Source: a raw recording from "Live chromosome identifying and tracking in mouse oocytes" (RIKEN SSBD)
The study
The authors film single live mouse oocytes by confocal 3D time-lapse for about 10 hours of meiosis I and follow individual chromosomes, to ask how chromosome size and position on the spindle relate to segregation errors.

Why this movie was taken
It is one of nine control-IgG oocytes from an experiment using Trim-Away (antibody-directed degradation) against the cohesin subunit Rec8; the controls are for comparison with Rec8-depleted oocytes, which are not in this set. Strain B6D2F1/J; mouse age, IgG dose and treatment time are unknown. Left: maximum projection of 17 planes 1.5 µm apart; magenta is H2B-SNAP (chromosomes), green is tdTomato-CENP-C (kinetochores), overlap whitish; channel identities are inferred from appearance. Right: transmitted light, middle plane, same field. Each panel is 30.4 µm wide, only part of the oocyte. 200 frames, 3 min apart according to the archive, 0 to 597 min from the start of recording. The file name indicates top-hat filtering and registration; shifting black edges come from registration. The field appears to follow the chromosomes, so their travel through the cell is not shown directly. The spindle is unlabelled and may lie at any angle. Contrast is fixed, with no bleach correction added.

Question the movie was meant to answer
How do the chromosomes and kinetochores of a control oocyte change in arrangement and position during the recording, and when?

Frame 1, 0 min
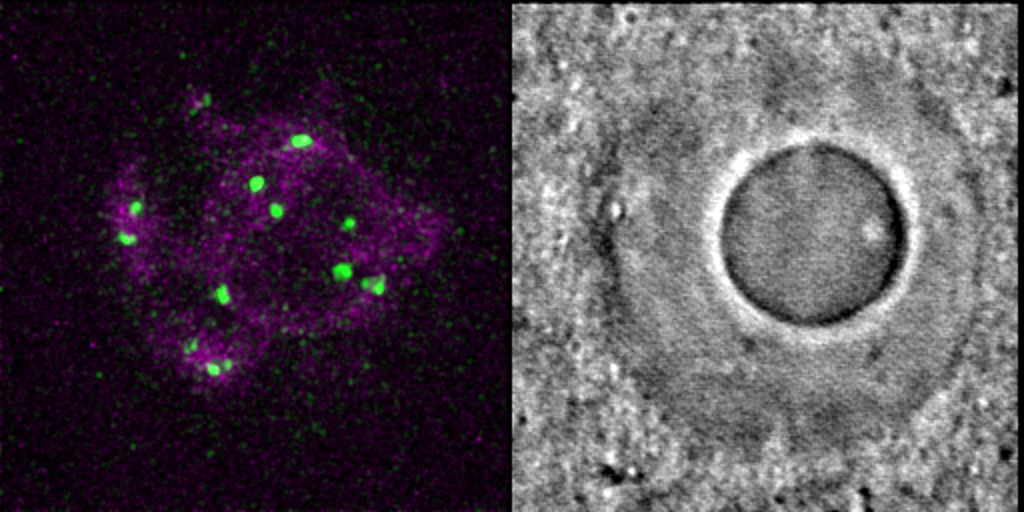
This mouse oocyte is still in prophase I arrest: the germinal vesicle, its large nucleus, is intact and no spindle-based arrangement exists yet. Transmitted light shows a smooth nucleoplasm about 22 µm across, bounded from granular cytoplasm, and within it a compact nucleolus about 11 µm wide.

The nucleus should hold 20 bivalents, each a pair of homologs joined by crossovers and by Rec8 cohesin along the sister arms. Normally, Cdk1 activation breaks down the envelope, the chromosomes condense, and microtubules assemble a spindle without centrosomes. The bivalents then biorient, with sister kinetochores acting together, until separase cleaves arm cohesin and homologs part. Control IgG should leave Rec8 in place, so this cell provides the baseline for chromosome and kinetochore behaviour.

H2B is weak and diffuse, so the chromatin is still largely decondensed and single bivalents cannot be told apart. Part of it follows the nucleolar surface and part extends outward toward the nuclear periphery. CENP-C marks only about a dozen foci, fewer than 40 sister-kinetochore pairs would give, so centromeres are probably clustered, as in the chromocentres of other mouse oocytes, though overlap in projection also lowers the count. Several foci overlie or border the nucleolus; others lie well away from it.

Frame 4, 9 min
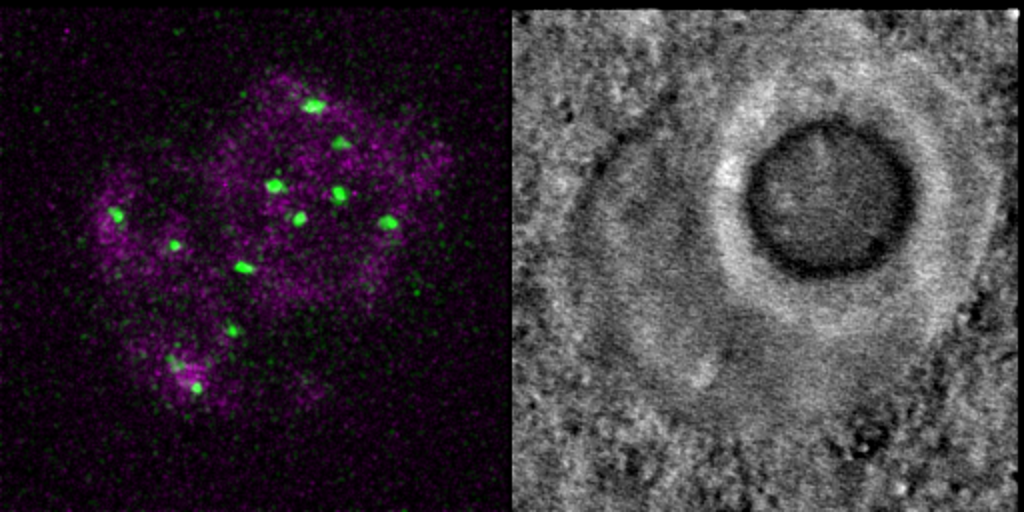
The oocyte is still in prophase I, with the germinal vesicle apparently intact: smooth nucleoplasm remains separate from the granular cytoplasm, and the nucleolus persists. The chromatin inside is mobile. Over the first 6 min, the CENP-C foci around the nucleolus shift together, those on one side moving several micrometres relative to the others while largely keeping their neighbours. This suggests that the nucleolus and its attached chromatin are turning or tilting. In other mouse oocytes, cytoplasmic actin and microtubule forces agitate the nucleus, a likely cause here too.

Away from the nucleolus, the two foci in the lateral chromatin patch separate from about 2 to 4 µm, and one focus moves away from another cluster. Projection could exaggerate both separations. These are probably different centromere clusters drifting apart, not sister kinetochores splitting.

H2B stays diffuse, without clear condensation. The nucleolus looks about 1 µm narrower, but the abrupt change with a blurred rim fits a focal shift better than disassembly.

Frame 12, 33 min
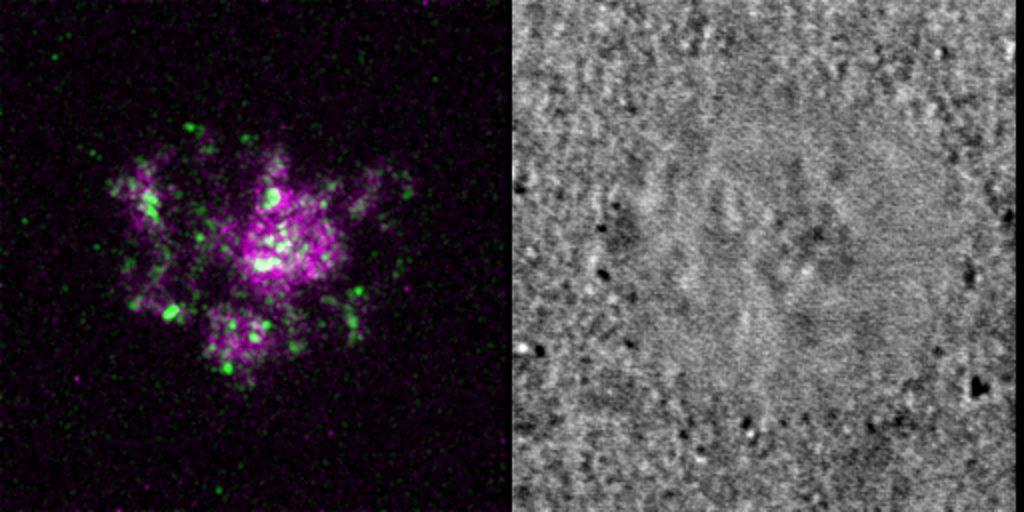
The oocyte has left prophase arrest: the germinal vesicle breaks down and the nucleolus disassembles, both mostly between 24 and 30 min. Until 24 min the nucleolus stays round and the nuclear boundary distinct; by 30 min only a small dark remnant and a faint, clear nuclear region remain. A sharp, roughly 11 µm nucleolus at 18 min supports the earlier reading of a focal shift. Rising Cdk1 activity, which dissolves lamina and nucleolus in other oocytes, is the likely trigger.

Chromatin that had formed a shell around the nucleolus collapses into a bright mass about 6–8 µm wide, probably because its support vanished while condensation progressed. Peripheral chromatin remains outside this mass, though its patches have moved inward by 33 min.

CENP-C foci become much more numerous between 30 and 33 min, including many small ones along the chromatin. Centromere clusters may be separating, but cytoplasmic CENP-C entering through the opened envelope and binding more broadly could also contribute. Cytoplasmic granules have not yet filled the clear region, and no spindle-based alignment is evident.

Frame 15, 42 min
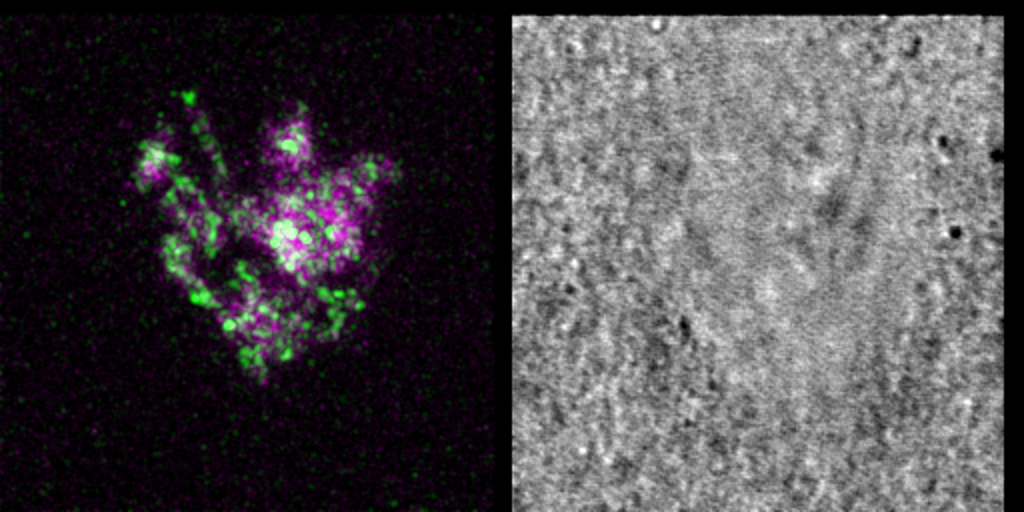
The chromosomes are resolving into condensing threads while the former nucleus loses its round shape. Its granule-poor region, roughly round and about 19 µm across at 33 min, is by 42 min about 15 µm wide but over 20 µm long, without a sharp boundary. Its area changes little, so cytoplasm is probably pushing in from two sides and remoulding the region rather than filling it.

CENP-C signal on the chromatin strengthens until about 39 min, then holds, and now beads along strands several micrometres long. One strand, about 5–6 µm, carries a brighter focus at its outer end, as expected for a mouse chromosome with a terminal centromere. This favours broader CENP-C loading along chromosome arms over unclustering as the main source of the many small foci, which therefore cannot be counted as kinetochores. The larger bright foci still include clustered centromeres.

H2B in the central mass looks looser and more mixed with CENP-C. A centromere-bearing patch at its edge moves about 2 µm away, leaving a gap by 42 min. Condensation or early microtubule forces could cause this; projection may exaggerate it. Neither spindle-like alignment nor a chromosome ring is evident.

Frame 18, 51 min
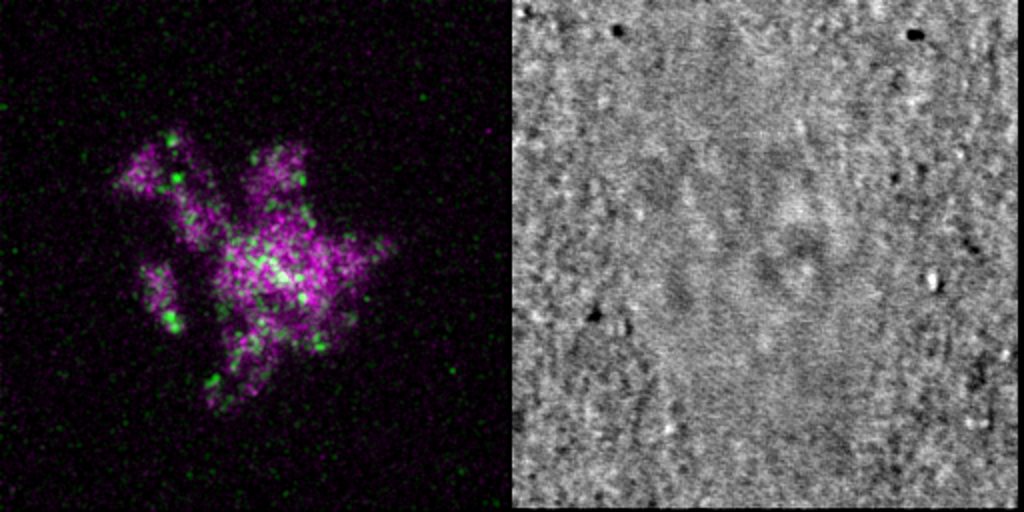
The oocyte's chromosomes are separating into individual bodies around a central cluster, and CENP-C is leaving the arms. At fixed contrast, the beaded signal fades steadily from 42 to 51 min while H2B stays bright, leaving fewer, more discrete foci, so the broad arm loading was transient. Release into the cytoplasm or redistribution to centromeres could explain this; bleaching alone fits poorly after the earlier rise. The bright central foci also become smaller and dimmer, and the cluster in one outer patch splits into two by 48 min, consistent with centromeres unclustering.

Between 45 and 48 min, an elongated body about 5 µm long breaks contact with its neighbours, leaving a gap of about 2 µm. Its strongest CENP-C focus sits at one end, so it is probably one bivalent or a small group. Meanwhile the nearby chromatin lobe merges with the central mass, though the whole set still spans about 17 µm. Early microtubules may be gathering chromosomes inward, but no spindle axis is evident.

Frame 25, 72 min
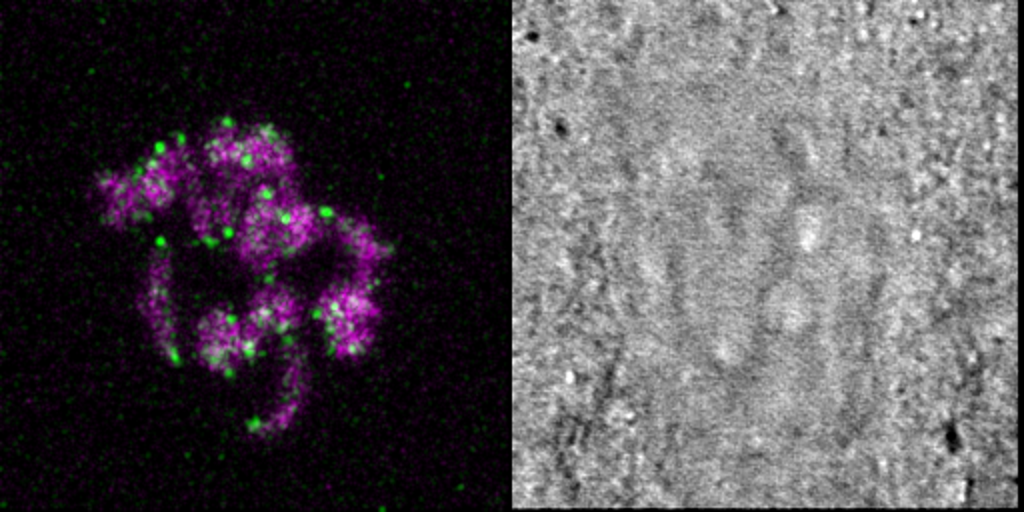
The oocyte's central chromosome cluster is breaking up, probably as microtubules begin to act on the bivalents. One large lobe pulls clear between 54 and 57 min, and between 69 and 72 min the rest of the cluster divides, leaving groups around chromatin-poor gaps. The set still spans about 17–19 µm, so the earlier idea of inward gathering is not supported. In other mouse oocytes, a growing microtubule ball pushes chromosomes to its surface; that would fit here, but no spindle axis is evident.

The isolated body now looks like a single bivalent. Its two CENP-C foci sit together at one end until 60 min, but by 66 min each end carries one. It then straightens, lengthening from about 4 to 7 µm by 72 min. Opposing pulls on its homologous kinetochores are likely, though unfolding or rotation in projection could contribute; stable biorientation is not shown. Arm-associated CENP-C, after its steep fall, has nearly levelled off at about half its 39–42 min peak, so some still coats the arms; against it the kinetochore foci stand out more sharply, many at chromosome edges.

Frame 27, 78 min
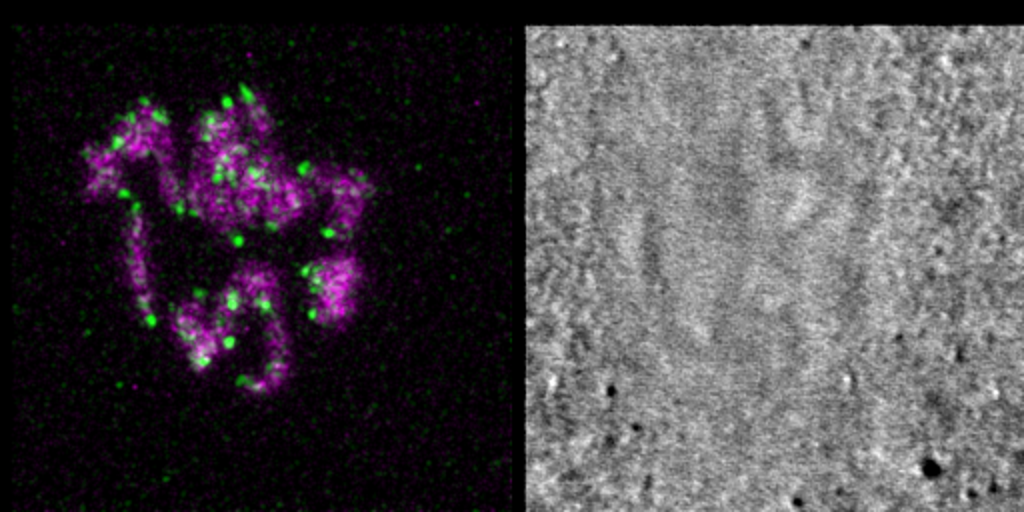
The bivalents keep separating into individual bodies, while the set still spans about 17–18 µm, so they are rearranging within a shell-like group rather than gathering or aligning. Between 75 and 78 min the chromatin bridge on one flank parts, leaving a gap of about 1 µm with a CENP-C focus at the freed end. The compact body beyond it now carries its brightest foci on the side facing the chromatin-poor centre, whereas at 72 min they were scattered across it. This could mean that kinetochores are engaging microtubules inside the set while arms point outward, but rotation in projection could also explain it, and foci elsewhere still lie on outer edges.

The isolated bivalent stays about 7 µm long with a focus at each end, which fits sustained opposing pulls but does not prove biorientation. A second elongated body with terminal foci becomes distinct beside the central cluster. That cluster's parts merge again in projection, so its earlier division was at least partly temporary.

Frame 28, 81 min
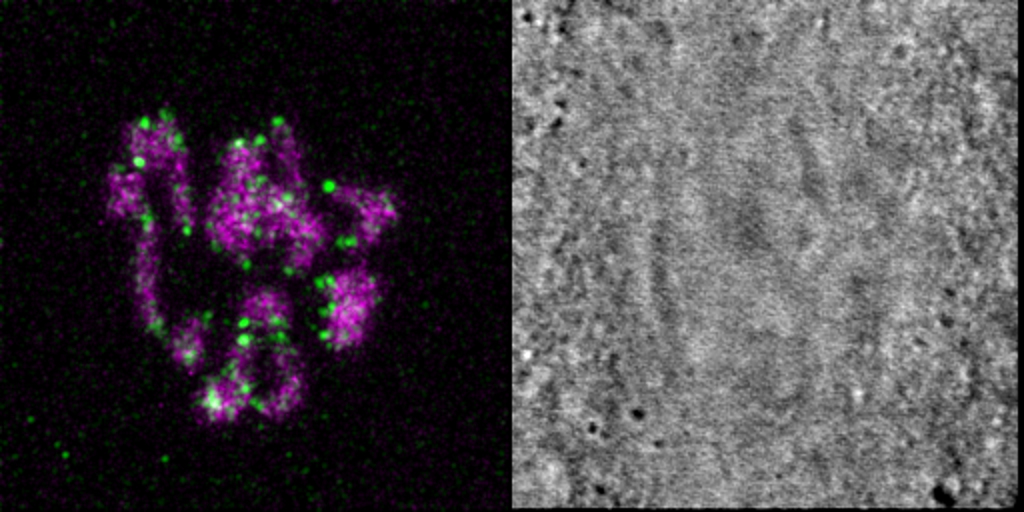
The oocyte's bivalents keep sorting into individual bodies, and more of their kinetochores now border the chromatin-poor centre. A bivalent-sized body beside the central cluster comes clear of it, leaving a gap of about 1 µm with a CENP-C focus at its inner end. In the group opposite, one chromatin patch separates into two bodies, while other parts stay connected.

The compact flank body keeps its foci on its inner side, and two more foci lie along the central cluster's inner edge. Persistence makes a momentary rotation less likely and fits kinetochores engaging microtubules inside the set, although several foci still lie on outer edges.

The isolated bivalent remains about 7 µm long, so it is probably still under tension, but the CENP-C focus at its far end has dimmed, perhaps from a shift between planes. The set still spans about 17–18 µm, without a shared alignment.

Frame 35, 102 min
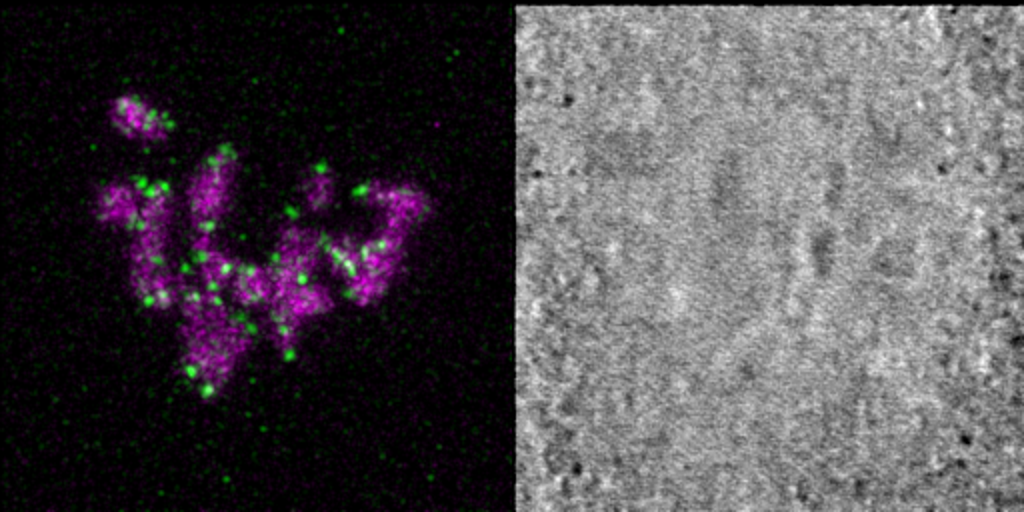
The oocyte's bivalents are breaking out of the shell-like group and beginning to share a direction, probably as a bipolar spindle starts to form. By 87 min, a compact body with CENP-C at its edge has separated from one flank; it stays apart, about 2–3 µm from its neighbours. The opposite flank body also splits by 87 min. The central cluster, still compact at 90 min, opens by 96 min into roughly parallel lobes, some elongated and with CENP-C foci at their ends. That fits opposing pulls along a common axis, though not proven biorientation.

Between 99 and 102 min, outer bodies close onto the central ones, filling much of the chromatin-poor gap and leaving a crescent about 20 µm across. Other mouse oocytes form a prometaphase chromosome belt around the young spindle; this may be an early, tilted one, but the abrupt change could partly be rotation. The long bivalent merges in projection with its neighbour by 90 min, so its tension can no longer be followed.

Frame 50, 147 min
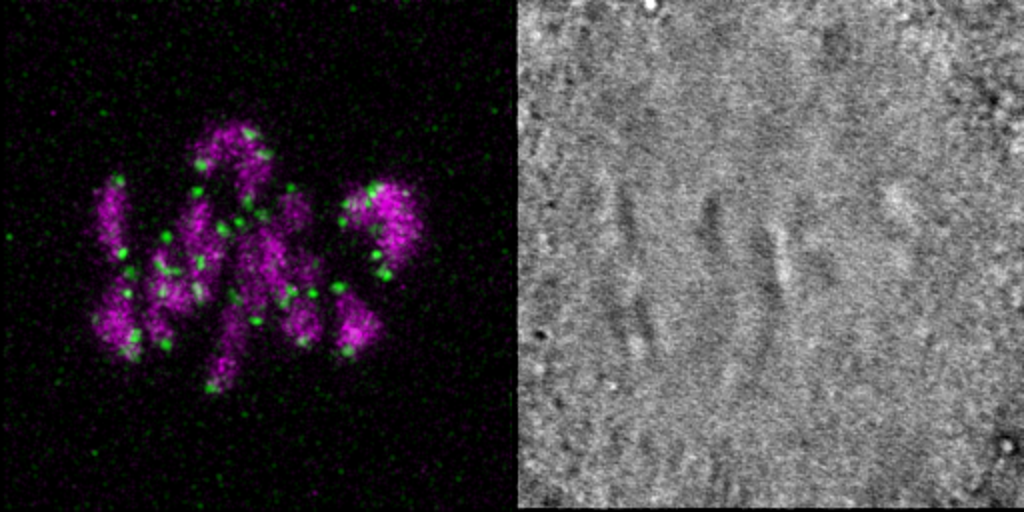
The oocyte is in prometaphase, and by the end of this interval most of its bivalents share one direction, probably because a bipolar spindle is organizing around them. By 108 min the outlying lobe breaks up and frees a single bivalent, and by 117 min the distant small body has joined its nearest flank. At 120–123 min half of the set still curves around a chromatin-poor hole. Only from about 126 min do elongated bodies lie roughly parallel, many with CENP-C foci at opposite ends, along the same direction as streaks in the granule-poor zone in transmitted light. Their persistence strengthens the case for opposing pulls on homologous kinetochores, although stable biorientation remains unproven. The freed bivalent stays 4–5 µm long with a focus at each end until it begins to overlap neighbours at about 141 min.

Bivalents at the margins behave differently. From 126 min, one bright flank group keeps its foci toward the set and its chromatin outward, and a bent body at one end of the set arches the same way. That is expected if spindle microtubules hold kinetochores while arms are pushed away.

Congression is incomplete: bodies still scatter over about 16 µm along the shared direction. A gap between the central groups, clear from 126 to 138 min, narrows by 147 min.

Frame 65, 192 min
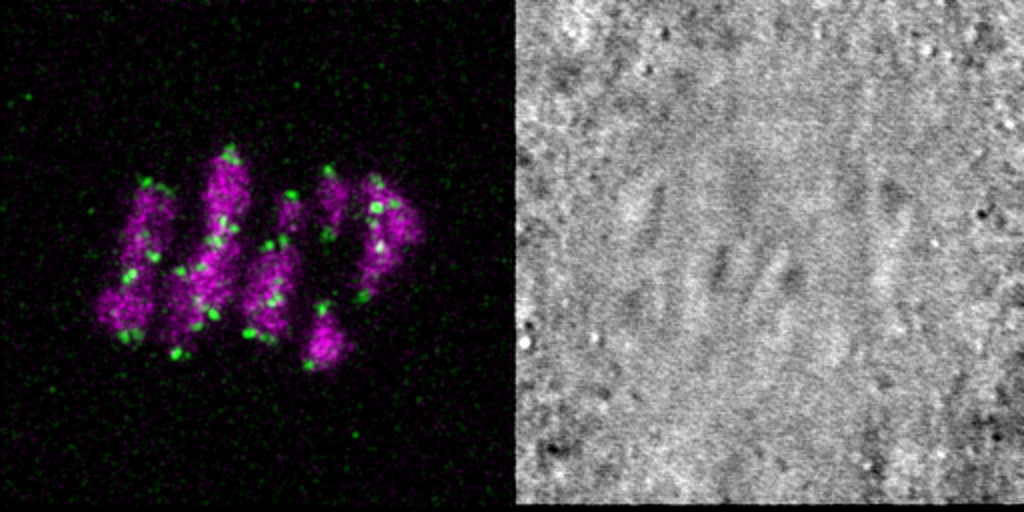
The oocyte is still in prometaphase, and its spindle is drawing stray bivalents back into the main set, though not yet onto one plate. Spread along the shared direction rises to about 17–18 µm at 162–168 min, when one bivalent-like body lies beyond the set at each end. Both rejoin by 177 min, and the spread stays near 13–14 µm from 186 min, while the width remains about 19–20 µm. The returning body that was bent, with CENP-C at both ends, is straight by 177 min, probably as its homologous kinetochores gain opposing pulls.

The bivalents now form parallel columns, some with foci midway as well as at the ends, suggesting two bivalents nearly in tandem. This could be incomplete congression, or the near and far sides of a tilted chromosome belt overlapping in projection. The chromatin-poor gap at one flank fits either.

Between 168 and 192 min the columns and transmitted-light streaks tilt together by roughly 10–20°, so the spindle or whole oocyte probably turned. Flank chromatin still bulges outward.

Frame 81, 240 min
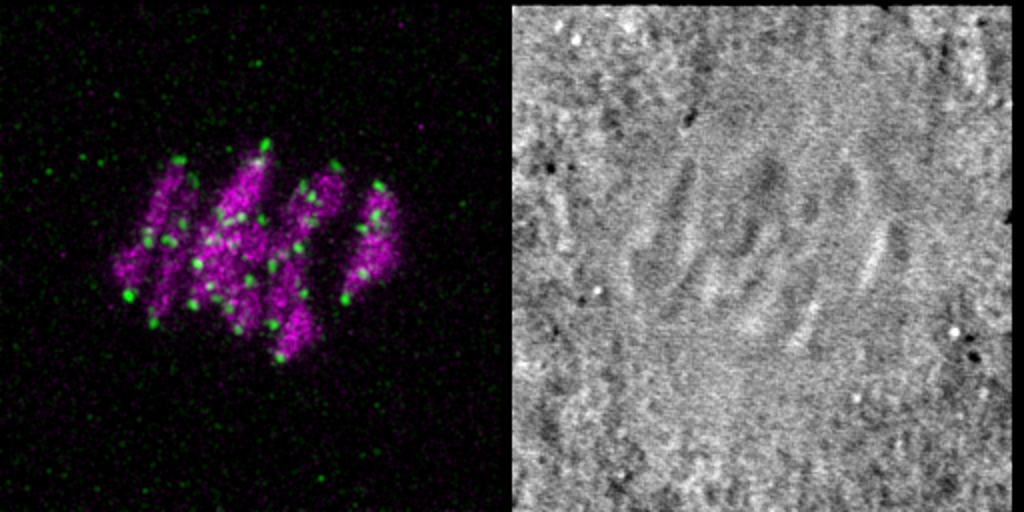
The oocyte remains in prometaphase, about 3.5 h after germinal vesicle breakdown. Its spindle keeps shuffling bivalents along the shared direction without forming one plate. Spread in that direction rises from 13 to about 15 µm at 216 min, as separate columns lengthen or slide apart and bodies sit beyond them at one end. It is back near 13 µm by 225 min and stays there, while width falls gradually from about 19 to 17 µm.

At 231 min many CENP-C foci lie midway as well as at both outer ends, resolving two tiers of bivalents; by 240 min these overlap in the middle. Two tiers fit opposite sides of a tilted chromosome belt, so part of the compaction may be a change in viewing angle, but incomplete congression remains possible.

The flank group beside the chromatin-poor gap loses much of its outward bulge and becomes rod-like, about 7 µm long with foci at each end. Its kinetochores are probably coming under opposing pulls. No homologs have separated into two sets.

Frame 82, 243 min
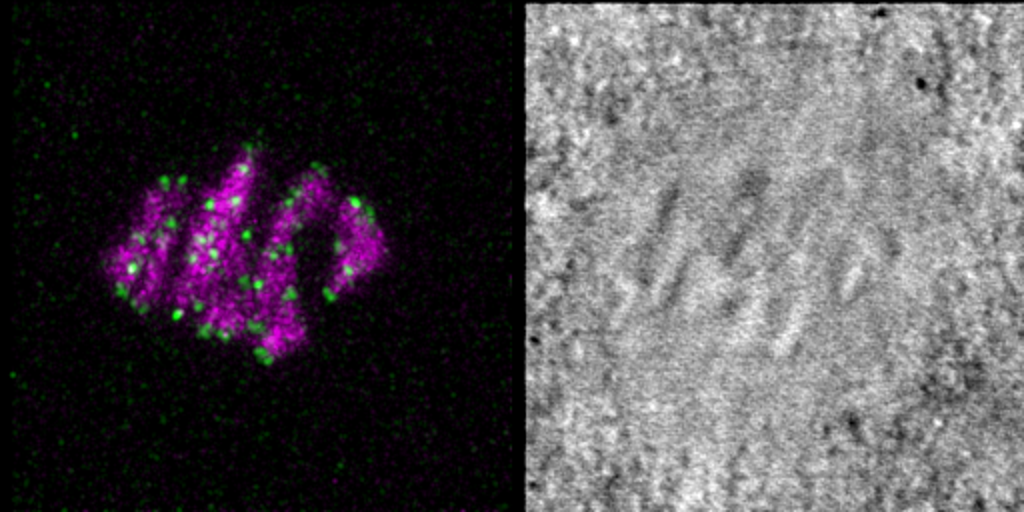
The oocyte remains in prometaphase. Its bivalents keep their shared direction while both flanks of the set change shape, with little net congression: spread slips only from about 13 to 12 µm and width stays near 17 µm.

The outer flank group shortens from about 7 to 6 µm and bows, chromatin bulging outward again while its end foci remain. The earlier straightening was therefore not a settled state; tension on its kinetochores probably fluctuates, although rotation of several overlapping bivalents could give the same outline. The opposite flank also looks about 1–1.5 µm shorter, which favours some turning of the whole set.

Beside the bowed group, the neighbouring bivalents now form a continuous arc, and the two approach at one end, nearly enclosing a chromatin-poor gap. This modestly supports a tilted belt around the spindle interior. Some terminal CENP-C foci look paired, possibly resolved sister kinetochores or neighbouring bivalents, but movement between planes could contribute. Homologs have not separated.

